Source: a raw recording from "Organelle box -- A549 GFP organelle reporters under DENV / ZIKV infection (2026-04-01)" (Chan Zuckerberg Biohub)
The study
Live A549 human lung adenocarcinoma cells, each well carrying one GFP-tagged organelle marker (SEC61B, TOMM20, EEA1 or CLTA), were filmed uninfected or after addition of Dengue or Zika virus, with two replicate wells per condition for each marker.

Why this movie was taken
It is one field of many in a survey of organelles during infection, not chosen for what it shows. This field is from well C6, Zika virus condition; 17 Zika fields (wells C5, C6), 17 Dengue fields and 16 uninfected fields share this marker. Left panel: GFP-tagged EEA1, marking early endosomes, as a maximum projection that may not span the whole cell depth, shown with gamma 0.7 and fixed contrast; the brightest parts can saturate. Right panel: label-free phase of the same field, one plane. No channel reports which cells are infected. There are only 4 frames, at 0, 6, 12 and 18 h after the first; filming began a few hours after virus was added, exact delay and dose not given. Cells can move, divide or detach unseen between frames. Scale 0.352 µm per pixel; no correction for bleaching, drift or focus was added.

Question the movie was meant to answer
Do the EEA1 signal (its brightness, number and distribution of spots) and the cells' number and shape change over 18 h in a Zika-exposed well, and does any change differ from uninfected wells?

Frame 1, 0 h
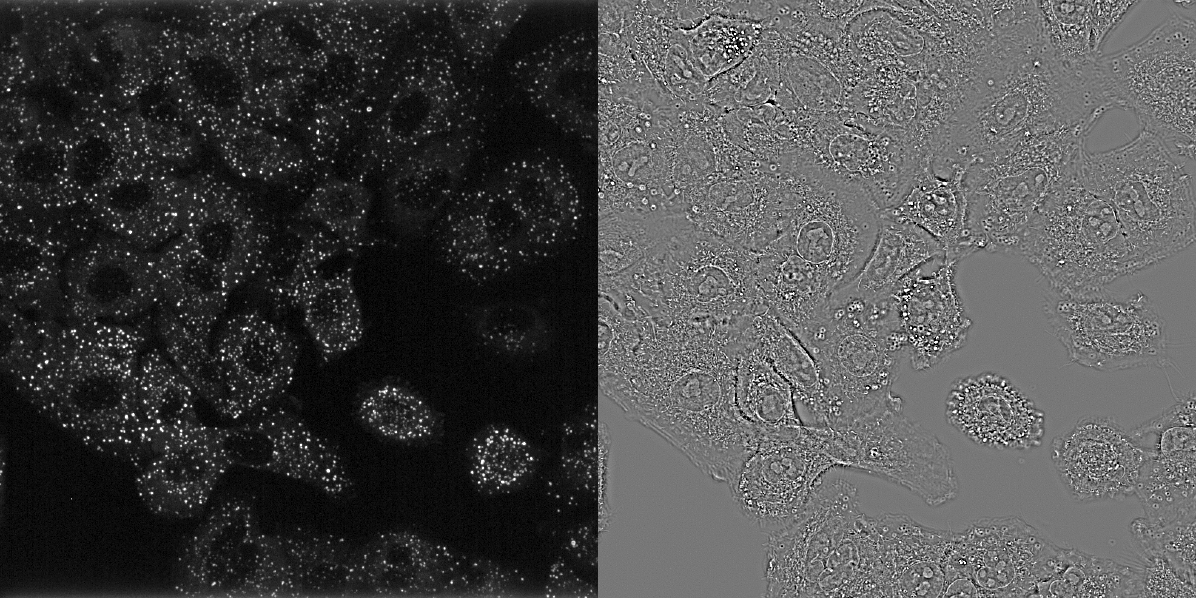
These A549 lung epithelial cells carry GFP-tagged EEA1, a tether that Rab5 and the lipid PI3P recruit to early endosomes, where it helps incoming vesicles dock and fuse. Each spot is therefore probably one early endosome or a tight cluster, and the diffuse haze is EEA1 not bound to resolvable endosomes. Cargo normally passes through this compartment within minutes, then recycles or moves toward lysosomes. In other work, Zika enters by clathrin-mediated endocytosis, escapes from acidifying endosomes and replicates on ER membranes. Because filming starts hours after virus addition, the movie mainly tests how the endosome population and the cells fare later, rather than first entry.

At this point most cells are spread and attached in a sheet bordering open substrate, with intact nuclei and nucleoli in phase. Their endosomes are separate spots scattered through the cytoplasm, without one dominant perinuclear cluster. Marker level varies widely: a small isolated cell is dim, while two compact, granular cells beside the gap look crowded with bright endosomes. Their smaller, probably thicker bodies would concentrate spots in projection; they could be stressed, poorly spread or near division. Nothing here identifies infected cells, so this is a starting point, not a proven uninfected state.

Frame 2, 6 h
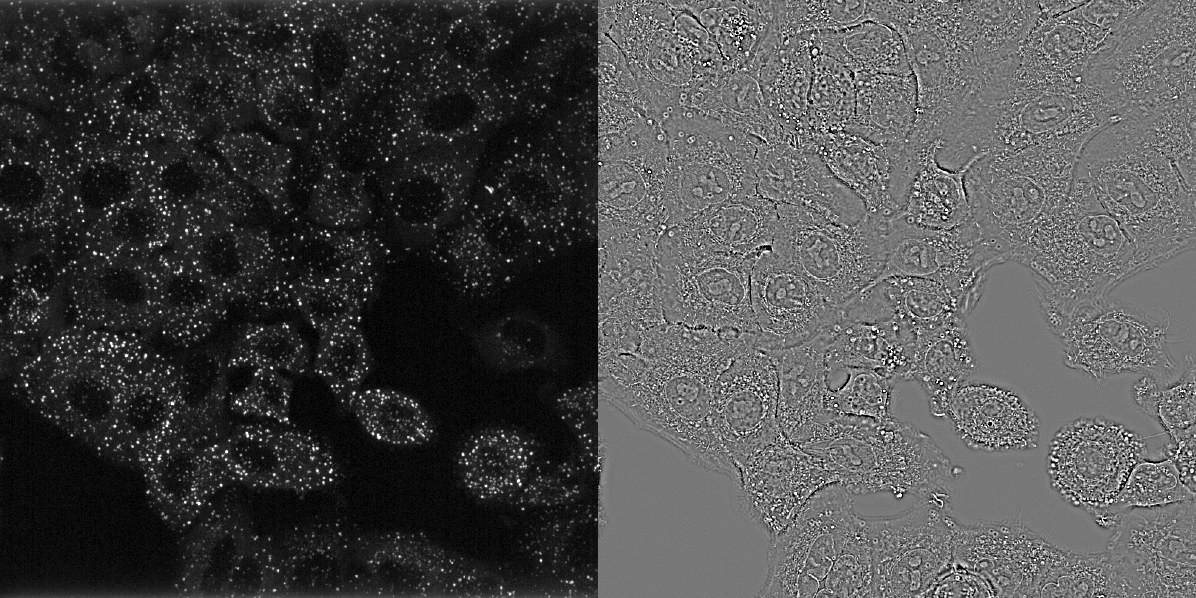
Over these six hours the cells mostly rearrange, while their early endosome system stays much the same. EEA1 spots remain separate and scattered around nuclei, with no collapse into a perinuclear mass, no loss of endosomal EEA1 into diffuse haze and nearly unchanged spot brightness. Tethering and membrane recruitment therefore probably continue, although similar spot patterns cannot tell us how fast cargo moves through or which cells carry virus.

The sheet remains attached and spreads, cutting open substrate from about 18% to 14% of the field and closing a small hole between neighbours. A long, thin cell at the gap has drawn into a broader body with endosomes surrounding its nucleus, and contact with the cells opposite now encloses a small opening. Nearby, two small angular cells lie where one larger endosome-rich cell was; division is plausible but unseen, and migration could also explain them. A rounded cell with a sharp phase rim, cut by the field's edge, is probably in mitosis.

The two compact cells have not been lost: the oval one has kept its shape and place while a neighbour's extension reached it, and the other is broader. That weakens, without excluding, the idea that they were dying. The isolated cell stays dim, consistent with lasting differences in marker level.

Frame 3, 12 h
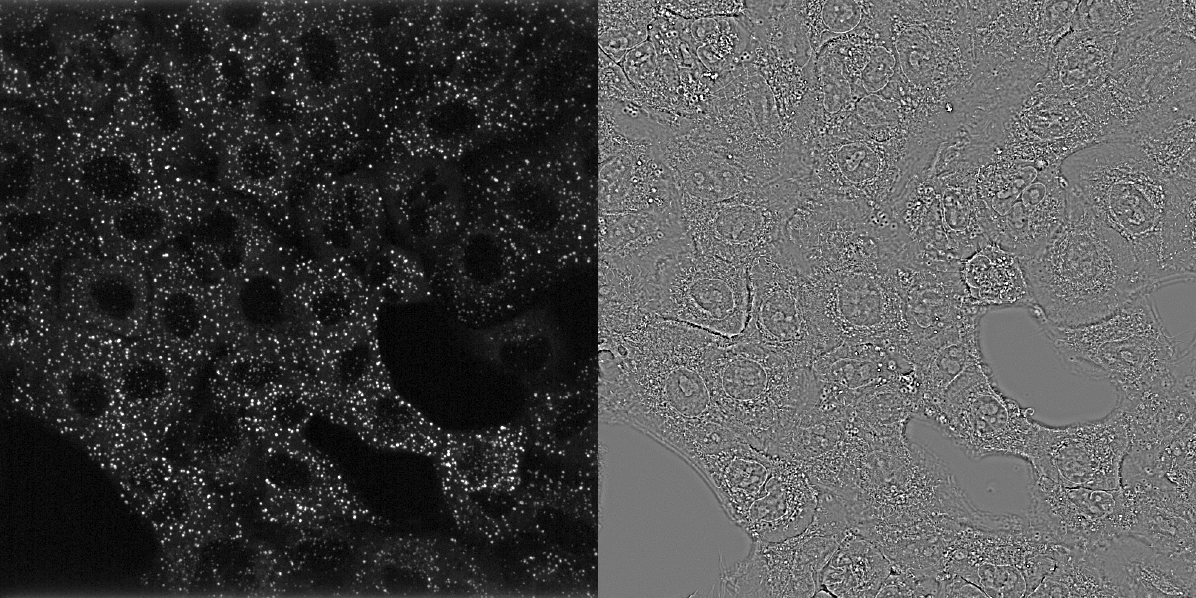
The cells use these six hours to spread and join, turning the irregular gap into two smaller openings separated by a cellular bridge, so open substrate falls to about 9% of the field. The endosome-rich oval cell that stood at the gap at 6 h has probably flattened into this bridge, and the round cell beside it is now squared off and joined to neighbours. Both outcomes further weaken the idea that these cells were dying. The smooth, inward-curved margins suggest actomyosin tension along the free edges, although actin is not labelled. One small, granular, angular cell sits beside the upper opening, its outlined nucleus to one side and most endosomes on the other; it is therefore probably in interphase, and may be stressed or poorly spread.

The early endosomes remain separate and scattered, including along the bridge's edges. In the formerly round cell they are still packed at about 12 per 100 µm², as at 0 h and nearly twice the average over the cells. Compact shape alone therefore does not explain its crowding, and the cell may simply carry more marked endosomes. The cells thus retain adhesion, spreading and endosomal EEA1 recruitment. Uninfected fields close gaps in the same way, so nothing here is evidently Zika-specific; some cells may still be infected.

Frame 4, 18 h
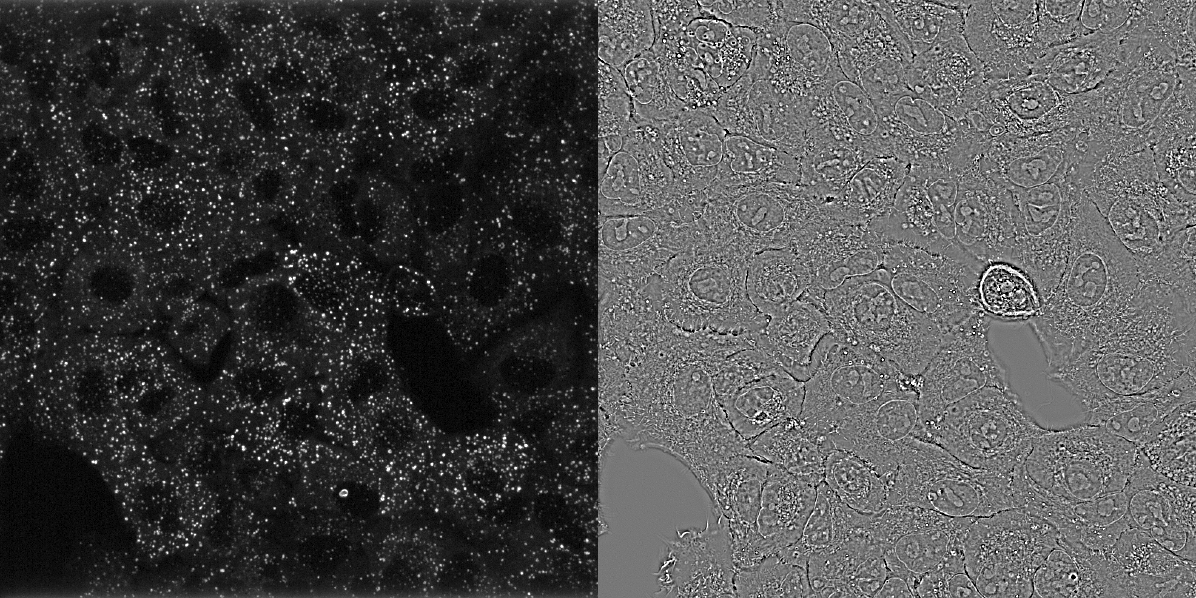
The sheet keeps healing: cells have closed the lower opening and narrowed the upper one to a slot, and open substrate is down to about 4% of the field. By eye, nuclei have risen from about 40 to about 60 since 0 h and several lie in close pairs, so division probably contributes, although migration could also fill the gap.

The small granular cell beside the upper opening, angular with an outlined nucleus at 12 h, is probably the one that is now teardrop-shaped with a sharp, refractile edge. Its endosomes line its periphery around a dim interior, as expected if a nucleus or mitotic apparatus excludes them. Because the rounding is new, entry into mitosis fits, but no chromosome plate is evident and the shape is not fully round, so detachment or stress remains possible. It shows no clear fragmentation. Uninfected fields also contain rounded, refractile cells.

Elsewhere EEA1 stays on separate spots of unchanged brightness. One cell carries an EEA1-coated ring about 3 µm wide overlapping the edge of its nucleus in projection, probably a macropinosome or swollen endosome. Rings of 3 to 4 µm also occur in uninfected cells, so it is no sign of infection.

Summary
In A549 cells, EEA1 is recruited to early endosomes by Rab5 and PI3P and helps incoming vesicles dock and fuse before cargo recycles or moves toward lysosomes. At 0 h, endosomes lay as separate spots through spread cells bordering an irregular gap, while two compact cells beside it were crowded with them. By 6 h, the sheet had closed a small hole, cells at the gap had changed shape, and a neighbour's extension had reached one compact cell; a rounded cell at the field's edge was probably in mitosis. By 12 h, cells had bridged the gap, leaving two openings; the formerly compact cells had probably joined the sheet, still dense with endosomes. By 18 h, cells had closed the lower opening and narrowed the upper to a slot. One small cell beside it, angular at 12 h, had become rounded. Open substrate fell from about 18% to 4% of the field. Endosomes stayed dispersed throughout, so EEA1 recruitment persisted while the cells spread, crawled and probably divided. Cargo flow was not measured.

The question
Largely yes for this field, partly for the comparison. EEA1 spots stay scattered, without perinuclear collapse or loss into haze. Detected spots rise by about 30% (roughly 2,300 to 3,000) and by about 18% per cell-covered area, while their brightness and apparent width stay level. Nuclei rise by eye from about 40 to about 60, so spots per cell stay near 50, and cells pack more closely. One cell is clearly rounded at 18 h, with no widespread cell loss. Three uninfected fields from two wells change the same way: cells fill open substrate, spots per covered area rise by 15 to 26%, and endosomes stay dispersed. Two other Zika fields rise by 3 and 29%. This field has denser spots than those controls, but already at 0 h and with more crowded cells. No Zika-specific change is therefore seen; a small effect, or one confined to a few infected cells, cannot be excluded, because infected cells are not identified.

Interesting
1. An EEA1-coated ring about 3 µm wide overlaps the edge of a nucleus at 18 h. It could be a macropinosome or an endosome swollen by excess fusion; overexpressed EEA1 itself enlarges endosomes in COS7 cells (PMC3673817). Its presence is fairly certain, its identity uncertain. Similar rings in two uninfected fields argue against a Zika-specific cause. Fluid-phase dextran, Rab5 and Rab7 markers, filming every minute and ring counts across all fields would test this.

2. The isolated dim cell stays dim after joining the sheet, at about 3 to 4 spots per 100 µm² from 0 to 18 h, while a once-compact bright cell keeps 9 to 12. This suggests lasting differences in marker expression rather than effects of contact or shape; moderately sure, since identity is inferred across six-hour gaps. Lineage tracking with antibody staining for total EEA1 would test whether endosomes themselves differ.

3. The small cell beside the opening is granular and angular, with an outlined nucleus, at 12 h, and teardrop-shaped and refractile at 18 h, with peripheral endosomes. Mitotic entry, detachment or infection-related stress are possible; confidence in any one is low, and uninfected fields also show rounded cells. DNA and caspase reporters, faster imaging, then viral-antigen staining would separate them.

